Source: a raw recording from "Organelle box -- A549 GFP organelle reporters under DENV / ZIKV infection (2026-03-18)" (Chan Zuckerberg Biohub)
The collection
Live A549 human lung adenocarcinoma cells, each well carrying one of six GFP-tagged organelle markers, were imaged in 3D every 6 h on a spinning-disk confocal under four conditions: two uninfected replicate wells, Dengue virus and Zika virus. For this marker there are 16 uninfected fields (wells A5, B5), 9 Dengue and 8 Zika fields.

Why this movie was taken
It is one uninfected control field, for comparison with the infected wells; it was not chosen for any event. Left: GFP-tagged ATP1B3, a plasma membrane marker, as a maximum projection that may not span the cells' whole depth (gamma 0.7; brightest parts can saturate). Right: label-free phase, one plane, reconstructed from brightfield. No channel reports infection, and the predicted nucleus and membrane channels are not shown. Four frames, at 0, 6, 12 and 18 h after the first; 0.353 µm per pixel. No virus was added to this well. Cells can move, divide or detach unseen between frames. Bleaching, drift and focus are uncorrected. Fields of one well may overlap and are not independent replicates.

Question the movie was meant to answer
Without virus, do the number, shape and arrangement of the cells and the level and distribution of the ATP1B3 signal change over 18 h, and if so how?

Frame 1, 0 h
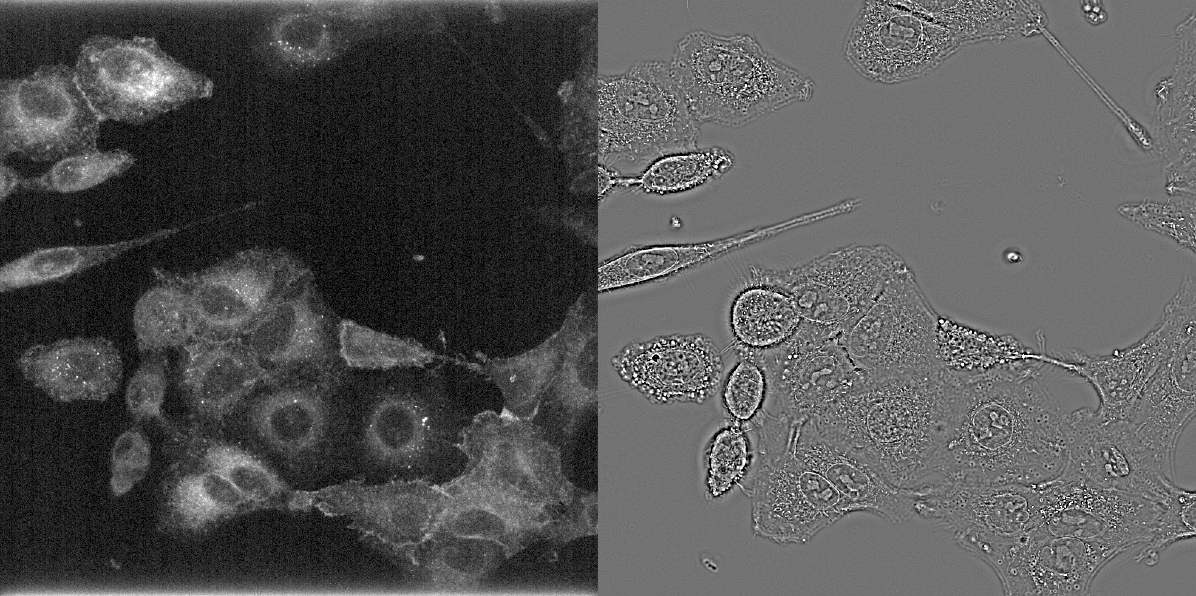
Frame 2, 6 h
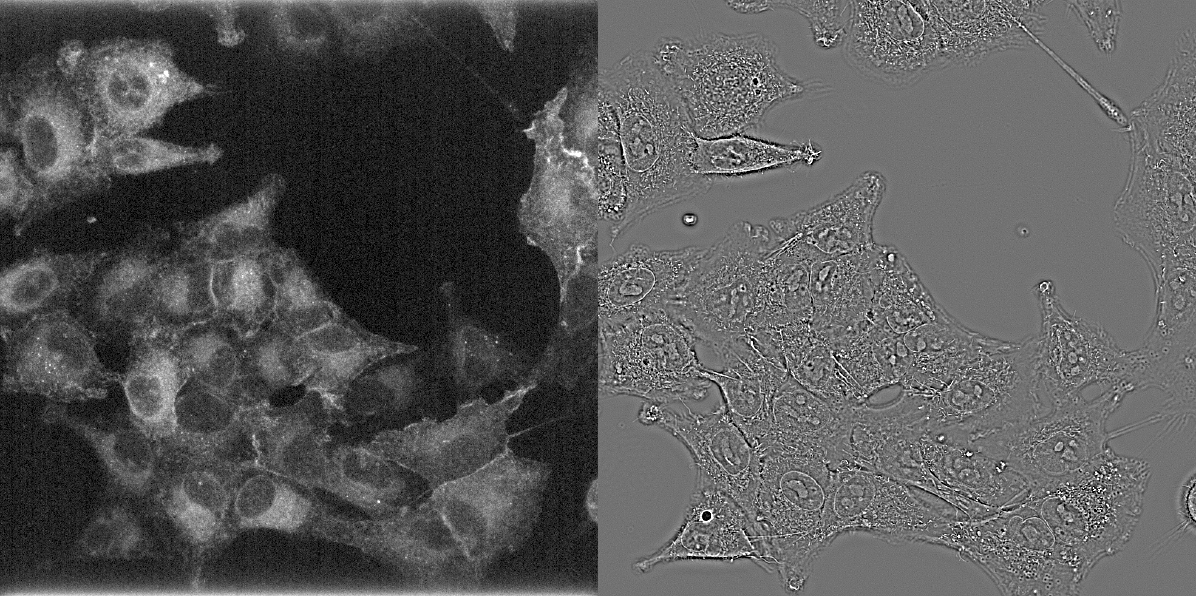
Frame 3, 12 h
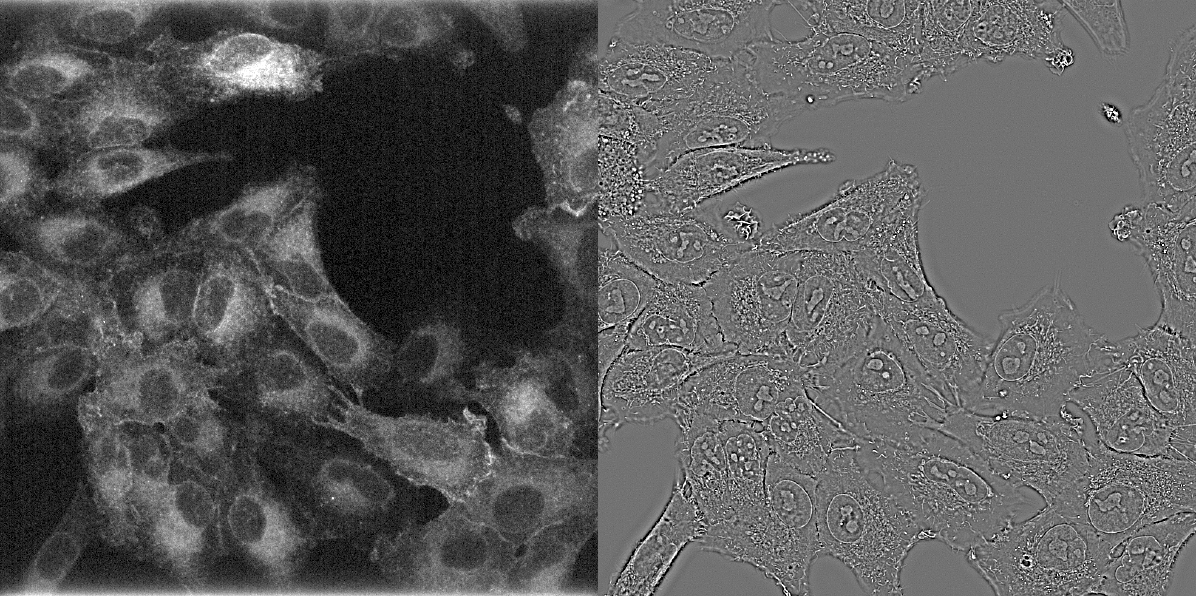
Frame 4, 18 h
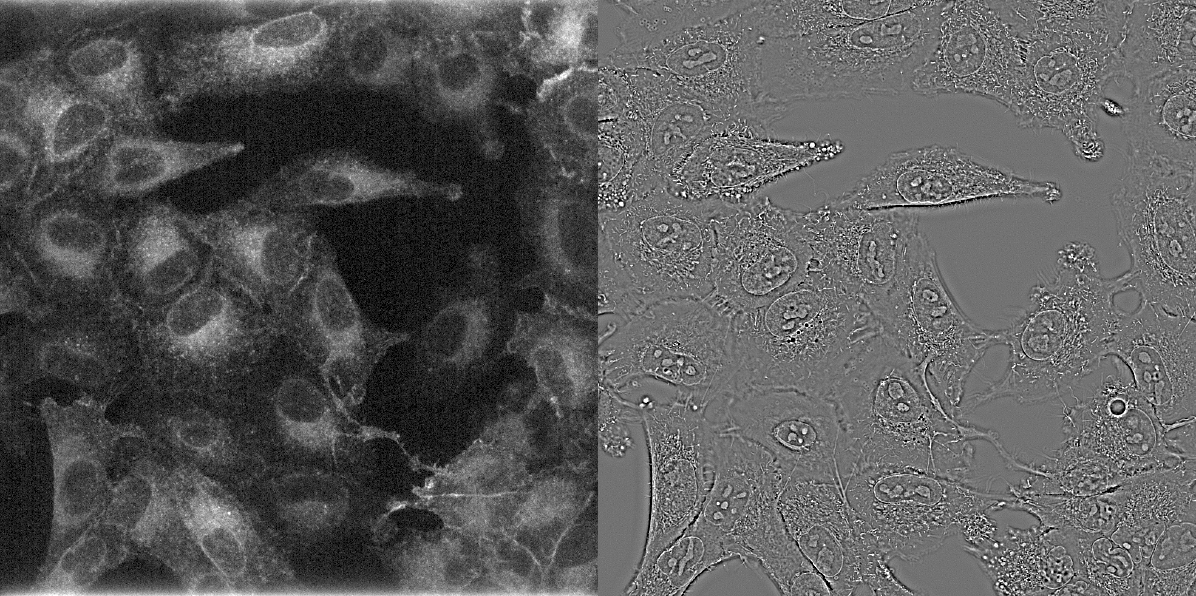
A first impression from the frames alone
Back-to-back cell pair: nuclei face each other, ATP1B3 crescents face outward, and the arrangement persists while the pair seems to turn. Frames: at 12 h two neighbouring nuclei lie side by side with a bright ATP1B3 crescent on the outer flank of each. At 18 h two nuclei at almost the same place lie on a diagonal, again with crescents on opposite outer sides. If they are the same cells, the pair axis turned by very roughly 50 degrees while each perinuclear pool stayed on the side away from its partner. Known: the secretory pathway is polarised around the centrosome, and sister cells can inherit mirror-image organisation. Inference: these may be sisters that keep mirrored ER/Golgi polarity, or cells whose mutual contact sets polarity. Either would mean crescent direction is organised by the pair, beyond the earlier idea that it may follow migration.

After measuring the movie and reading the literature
Touching cell pair keeps internal pools facing outward
In one control culture, what is probably the same pair of touching cells has its bright internal protein pools on opposite outer sides in three images over 12 hours while the pair turns, and 9 of 28 other close pairs in four control fields look alike, so this is a weak tendency whose cause was not tested.

What could not be tested comes first: no adhesion was perturbed, no Golgi or centrosome was stained, and frames are six hours apart. Cause and lineage therefore remain open.

The described pattern is there. At 12 h two neighbouring nuclei lie side by side, each with a bright ATP1B3 pool on its outer flank; at 18 h a pair in almost the same place lies on a diagonal, pools again outward. By hand, pools are within 23° of exactly outward while the axis goes from 8° to 64°; automatic outlines give up to 52° at 12 h. The same layout is already present at 6 h, with a straight bright border between the nuclei. Steps of about 9 µm make it likely that these are the same cells, but they may have swapped.

Is it a rule? In four uninfected fields, 12 of 31 close mutual-nearest pairs are back-to-back against 3.5 expected; without the featured pair, 9 of 28 against 3.1. Outside its field it is 5 of 18, with 3 of 8, 2 of 6 and 0 of 4 by movie. So adjacent pool angles are not fully random, but most close pairs are not back-to-back. Pools point away from the nearest neighbour on average (mean cosine 0.21 ± 0.05, 219 nuclei) and not from the third or fourth. Some results count against a contact-specific effect: pairs 20-30 µm apart still have a mean cosine of 0.15 (p=0.05) although no excess of back-to-back pairs, and without the featured pair the excess over simply avoiding the interface is marginal (p=0.04). Repeated frames and seeds placed with GFP in view make the p values optimistic.

The simplest reading is that contact or crowding puts the nucleus towards the neighbour and leaves the pool on the free side. Adhesion polarity and lack of room cannot be separated here. Sisterhood is possible: the nuclei were small at 6 h, and one of three rounded attached pairs elsewhere was followed by a back-to-back pair. The other two give no support, one straight-bordered pair was not back-to-back, and two pairs appear to change or lose the arrangement within 6 h. Strict inheritance, and the pair as an organising unit, are not shown. Migration was not tested.

Maximum projection could displace or hide pools in depth, but does not favour outward sides, and the single-plane phase image shows matching cytoplasm.

The record has no paper. The nearest paper opened, PMC7290758, covers Golgi behaviour around mitosis, not neighbour angles; the probable direct precedents could not be opened. This is a weak, plausible case of a known kind.

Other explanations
1. Lack of room alone (part of the best explanation; not separable from adhesion polarity here). For: only 9 of 62 pools in close pairs point inward. Outward exceeds sideways share under avoidance with the featured pair (27 outward, 26 sideways, p=0.004), but only marginally without it (22 and 25, p=0.04; under 16 µm p=0.06), and not at 20-30 µm (14 and 33, p=0.75). Partners' outwardness is correlated (r=0.32, joint count p=0.02), but that test includes the featured pair three times and shared crowding would also give it.

2. Sisters keeping mirrored organisation (about 0.15). For: at 6 h the nuclei are among the smallest measured (83 and 72 µm²; automatic median about 117); one rounded attached pair in other3 is followed at 12 and 18 h by an adjoining back-to-back pair in about the same place. Against: no division of the featured pair is seen. Of three rounded attached pairs examined, one had such a sequel (other3), one had none evident (other3), and one could not be traced (other4). A straight-bordered pair in other3 at 6 h is not back-to-back (offsets 56° and -164°).

3. Migration or free space sets each crescent (about 0.15). Not tested.

4. Coincidence picked out because it looks striking (about 0.15): most close pairs differ.

Separately, the 12 h and 18 h pairs may be different cells (about 0.15). Display or projection artefact: under 0.05.

Persistence is not general: an end-to-end pair in other2 appears to go from one pool facing inward at 0 h to back-to-back at 6 h, and a straight-bordered back-to-back pair in other4 at 12 h is no longer evident at 18 h.

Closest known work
Nearest opened: PMC7290758 (passages read), Golgi and centrosome through the cell cycle in RPE1 cells. Golgi elements stay near the spindle poles in mitosis and are compact in daughters. Same: a possible route to outward pools in new sisters. Differs: the passages read do not test pool angle against a neighbour; other cells and marker. Left as new: only a weak in-plane bias away from the nearest neighbour in ATP1B3-GFP A549 cells, and one pair that probably kept it.

PMC4357431 (passages read): CAP350 at junctions and centrosome/microtubule position in MDCK cells; apico-basal, not in-plane pairs.

PMC2791883 (abstract only): divisions giving daughters of mirror-image polarity in the zebrafish neural tube.

Leads from memory, not read: Desai et al. 2009 (E-cadherin contact, nucleus towards and centrosome/Golgi away), Dupin et al. 2009 (cadherins, nucleus and centrosome position), Albrecht-Buehler 1977 (mirror-image 3T3 daughters). Title searches did not find them; guessed ids for the first two were not in the collection. If recalled correctly, they leave little new.

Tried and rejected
Automatic blob detection gave many false nuclei, so nuclei were seeded by hand. The uniform-angle null was replaced by one that reproduces the masking by the neighbour; results barely changed. Whole-field registration was unusable. Nucleolar pattern could not settle identity, and dark droplets in the lower cell at 18 h are not evident at 12 h. The 0 h frame does not show the parents. Several distance cut-offs were tried without correction for multiple testing. Infected movies were opened but not measured.

